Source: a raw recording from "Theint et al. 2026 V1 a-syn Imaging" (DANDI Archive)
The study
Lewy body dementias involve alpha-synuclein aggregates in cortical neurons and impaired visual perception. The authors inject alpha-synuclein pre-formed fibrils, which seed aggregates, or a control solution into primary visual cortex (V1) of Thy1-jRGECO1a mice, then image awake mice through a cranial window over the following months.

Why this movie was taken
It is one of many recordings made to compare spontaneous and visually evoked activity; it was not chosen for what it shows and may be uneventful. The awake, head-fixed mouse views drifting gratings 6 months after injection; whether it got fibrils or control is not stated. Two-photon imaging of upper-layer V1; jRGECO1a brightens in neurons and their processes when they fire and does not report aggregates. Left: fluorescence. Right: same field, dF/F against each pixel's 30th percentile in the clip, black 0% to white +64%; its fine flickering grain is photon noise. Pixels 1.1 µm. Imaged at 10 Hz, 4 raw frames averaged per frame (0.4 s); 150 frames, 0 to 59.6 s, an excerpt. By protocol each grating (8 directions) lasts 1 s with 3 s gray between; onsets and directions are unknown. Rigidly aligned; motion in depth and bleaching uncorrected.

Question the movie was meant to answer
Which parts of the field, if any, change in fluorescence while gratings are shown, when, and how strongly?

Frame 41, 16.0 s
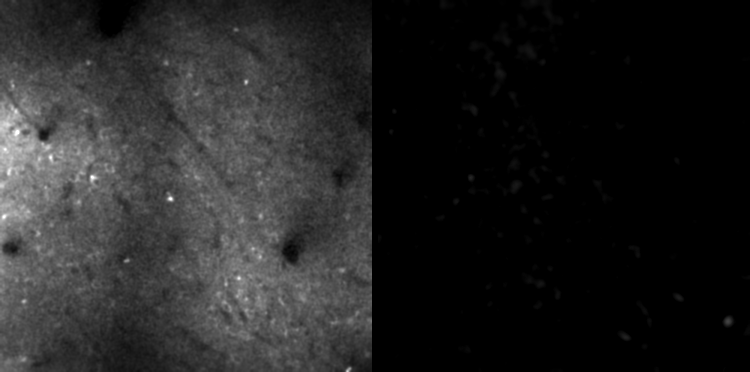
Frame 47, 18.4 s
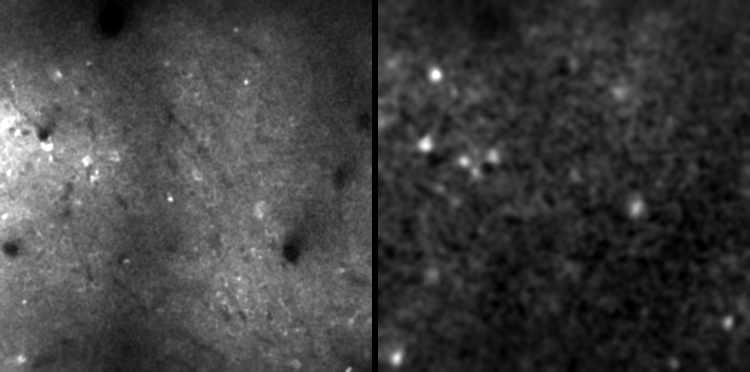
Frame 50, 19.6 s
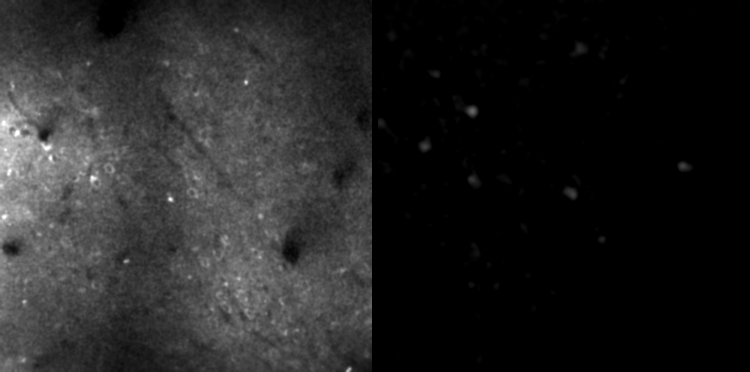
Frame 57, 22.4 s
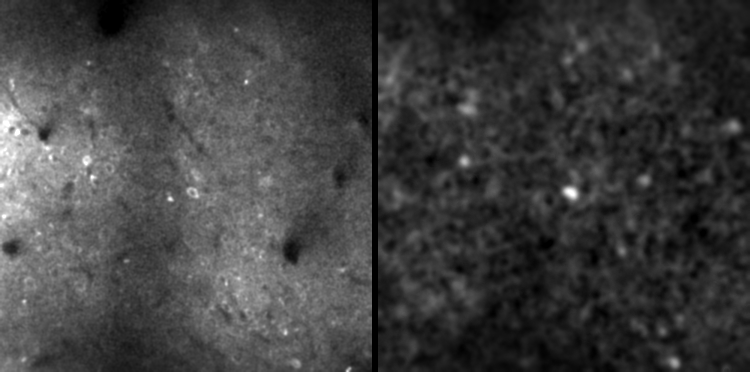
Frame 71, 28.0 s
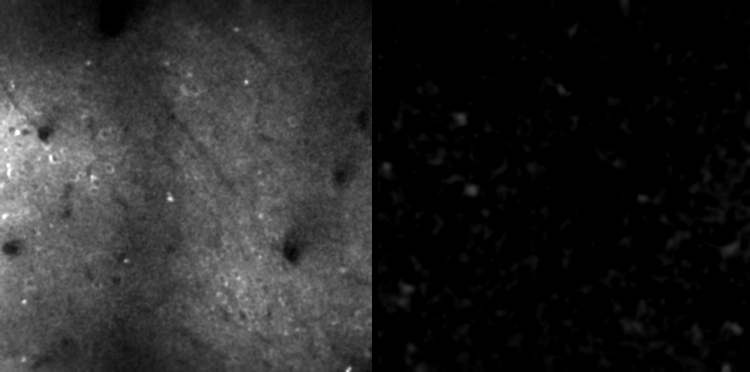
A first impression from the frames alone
Neuropil response size may itself repeat every 16 s: largest at 14.4, 30.4 and 46.4 s, weakest at 26.4, 42.4 and 58.4 s. The notes treat the 4 s neuropil rise as one generic response, but its strength seems to follow the same four-grating step as the somata. Broad, steep rises were noted at 14.4, 30.4 and 46.4 s (about 15% in one frame at 14.4 s, 28% at 46.4 s). Rises called weak fall at 26.4, 42.4 and 58.4 s, also 16 s apart. If the direction order is fixed, 16 s brings back one orientation, so the pooled neuropil would have an orientation preference. Intermingled tuning should average most of that away. A local or cardinal bias in the axons and dendrites here is my inference. Exceptions exist: 38.4 s is absent although 22.4 s is strong, and the state just before each response varies.

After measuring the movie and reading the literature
16-second repeat in background glow not established
While a mouse watched gratings, the background glow of its visual cortex rose about every 4 seconds, but only 4 of 11 pairs of rises 16 seconds apart agreed in being large or small, so the claimed 16-second repeat in rise size is not established; a weaker hint of a 32-second repeat also appears in a recording made without gratings.

First, what goes unanswered or against the claim. Grating directions, pupil and running are not in the file, so tuning cannot be tested directly. In the same mouse's second field the 16 s pattern is absent, and the test wrongly reports one in its black-screen movie.

What is seen is a brightening of the whole field about every 4 s, with a quarter of the slow-detrended variance against 1.5% before a black screen. The claim is that its size repeats every 16 s, as a shared orientation preference would produce.

A fixed grating order is plausible for mouse 899. Activity patterns over 80 cell-like spots repeat at 32 s in 2 of 2 grating movies and at 16 s in both, strongly in one (r=0.20) and barely in the other (r=0.02). They do so in 0 of 1 black-screen movie and 0 of 3 other mice. The order itself is inferred.

The background follows 16 s poorly. The rises at 14.4 and 46.4 s are large and those at 26.4, 42.4 and 58.4 s small, as reported. But 30.4 s is only 8th of 15, and 22.4 s is second without strong partners. Of 11 pairs 16 s apart, 4 agree for rise size and 5 for peak level. The first reader's own measure, the one-frame step, does favour the claim (7 of 11 pairs, p=0.027). Over four measures this becomes p=0.062, and it is lost without 46.4 s (p=0.19).

After correction 0 of 4 other grating movies show it; one reaches p=0.037 uncorrected.

The two largest rises start from the two deepest dips. That does not explain 14.4 s, which starts from an ordinary level. The cause of the unevenness is untested.

A better hint is a 32 s repeat in peak level: 7 of 7 pairs, p=0.004. It needs one particular window, is missing in rise size and in the second field, and the black-screen movie gives p=0.03 for the same measure. I give it about one chance in ten.

The test is weak: a 10-point effect is found 35% of the time. A small preference is not excluded.

Processing is unlikely to create a 16 s cycle, but a clip with 15 responses makes chance pairing easy. Depth motion or gain changes may add to single steps: stable contrast follows brightness, and dark areas rise as much as neuropil.

The nearest paper opened, PMC5519560, found direction information across neuropil patches that is lost when all are averaged. Patch-level repeats here resemble that, but that test also gives false positives without gratings. The source paper could not be read. Nothing new is established.

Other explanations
1. Field-mean orientation preference (16 s). For: one-frame step p=0.027; cell-like spots repeat at 16 s in main (r=0.20, p<0.001). Against: 4 of 11 pairs, negative in the mouse's other field. About 6%.

2. Field-mean direction preference (32 s). For: 7 of 7 peak-level pairs, p=0.004; main corrected over 16 and 32 s p=0.019. Against: rise size 4 of 7 pairs, one window only, second field p=0.37, black-screen control corrected p=0.026. About 12%.

3. Locally tuned patches without field-mean tuning. For: tile patterns after removing the field mean repeat at 32 s in 2 of 2 grating fields of mouse 899 (r=0.35, p<0.001; r=0.27, p=0.03) and at 16 s in 1 of 2 (p=0.01). Against: 0 of 2 with a pre-stimulus baseline, 0 of 3 other mice; the black-screen movie gives p=0.02 at 16 s for the baseline version and p<0.001 at 24 s for the peak version, so this test is also prone to false positives; leaked cell light remains. May coexist with the best explanation; unproven.

4. Depth motion or gain. For: contrast of stable structures follows brightness (r=0.71, slope 0.32); frame-template correlation falls as brightness rises (r=-0.41) and sharpness index r=-0.85, the latter partly expected from photon noise. Dark/vessel areas rise equally. Against: sideways shift at most 0.45 px, r=0.08. Not excluded for single steps; about 5% as main cause.

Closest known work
Nearest, opened: PMC5519560 (passages). Same: two-photon neuropil responses to moving gratings in mouse V1 layer 2/3, coherent across the field. Differs: OGB and GCaMP6s, known directions. It reports direction information across neuropil patches, which is lost when all patches in a field are averaged. Left as new: nothing established; only an unproven hint of a field-mean 32 s repeat.

PMC9588922, opened (passages): behaviour; cites cardinal over-representation among mouse V1 cells; no neuropil measurement in the passages read.

PMC6181368, opened (passages): Thy1-jRGECO1a cell responses to 8-direction gratings; the passages read give no neuropil tuning.

PMC8643497, abstract only: alpha-synuclein seeding and cortical circuits; different question.

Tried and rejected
Masks (neuropil, cells, dark/vessel, four quadrants) largely share one ordering. Rise-size baselines of 1-6 frames give 16 s p=0.07-0.11. A 10-phase scan gives scattered small p values in every movie, down to 0.003 in mouse 285 for rise size at an off-response phase. Matching the second field by estimated trial index gives r of about -0.2.

Corrected from my first draft: I had omitted the favourable one-frame step result, and had said low starting level explains the pattern generally; it fits 22.4 and 46.4 s but not 14.4 s.

Excerpting and processing: the 60 s clip holds only 15 responses and fewer than two full 32 s cycles, so chance pairing is easy. Averaging 4 raw frames (0.4 s) can change a one-frame step according to where onset falls in the bin; with a 4 s period the bin phase stays fixed, so it should not create a 16 s cycle (inference; raw frames not available). The right panel's percentile baseline was not used. Intensities were recovered from 8-bit images.

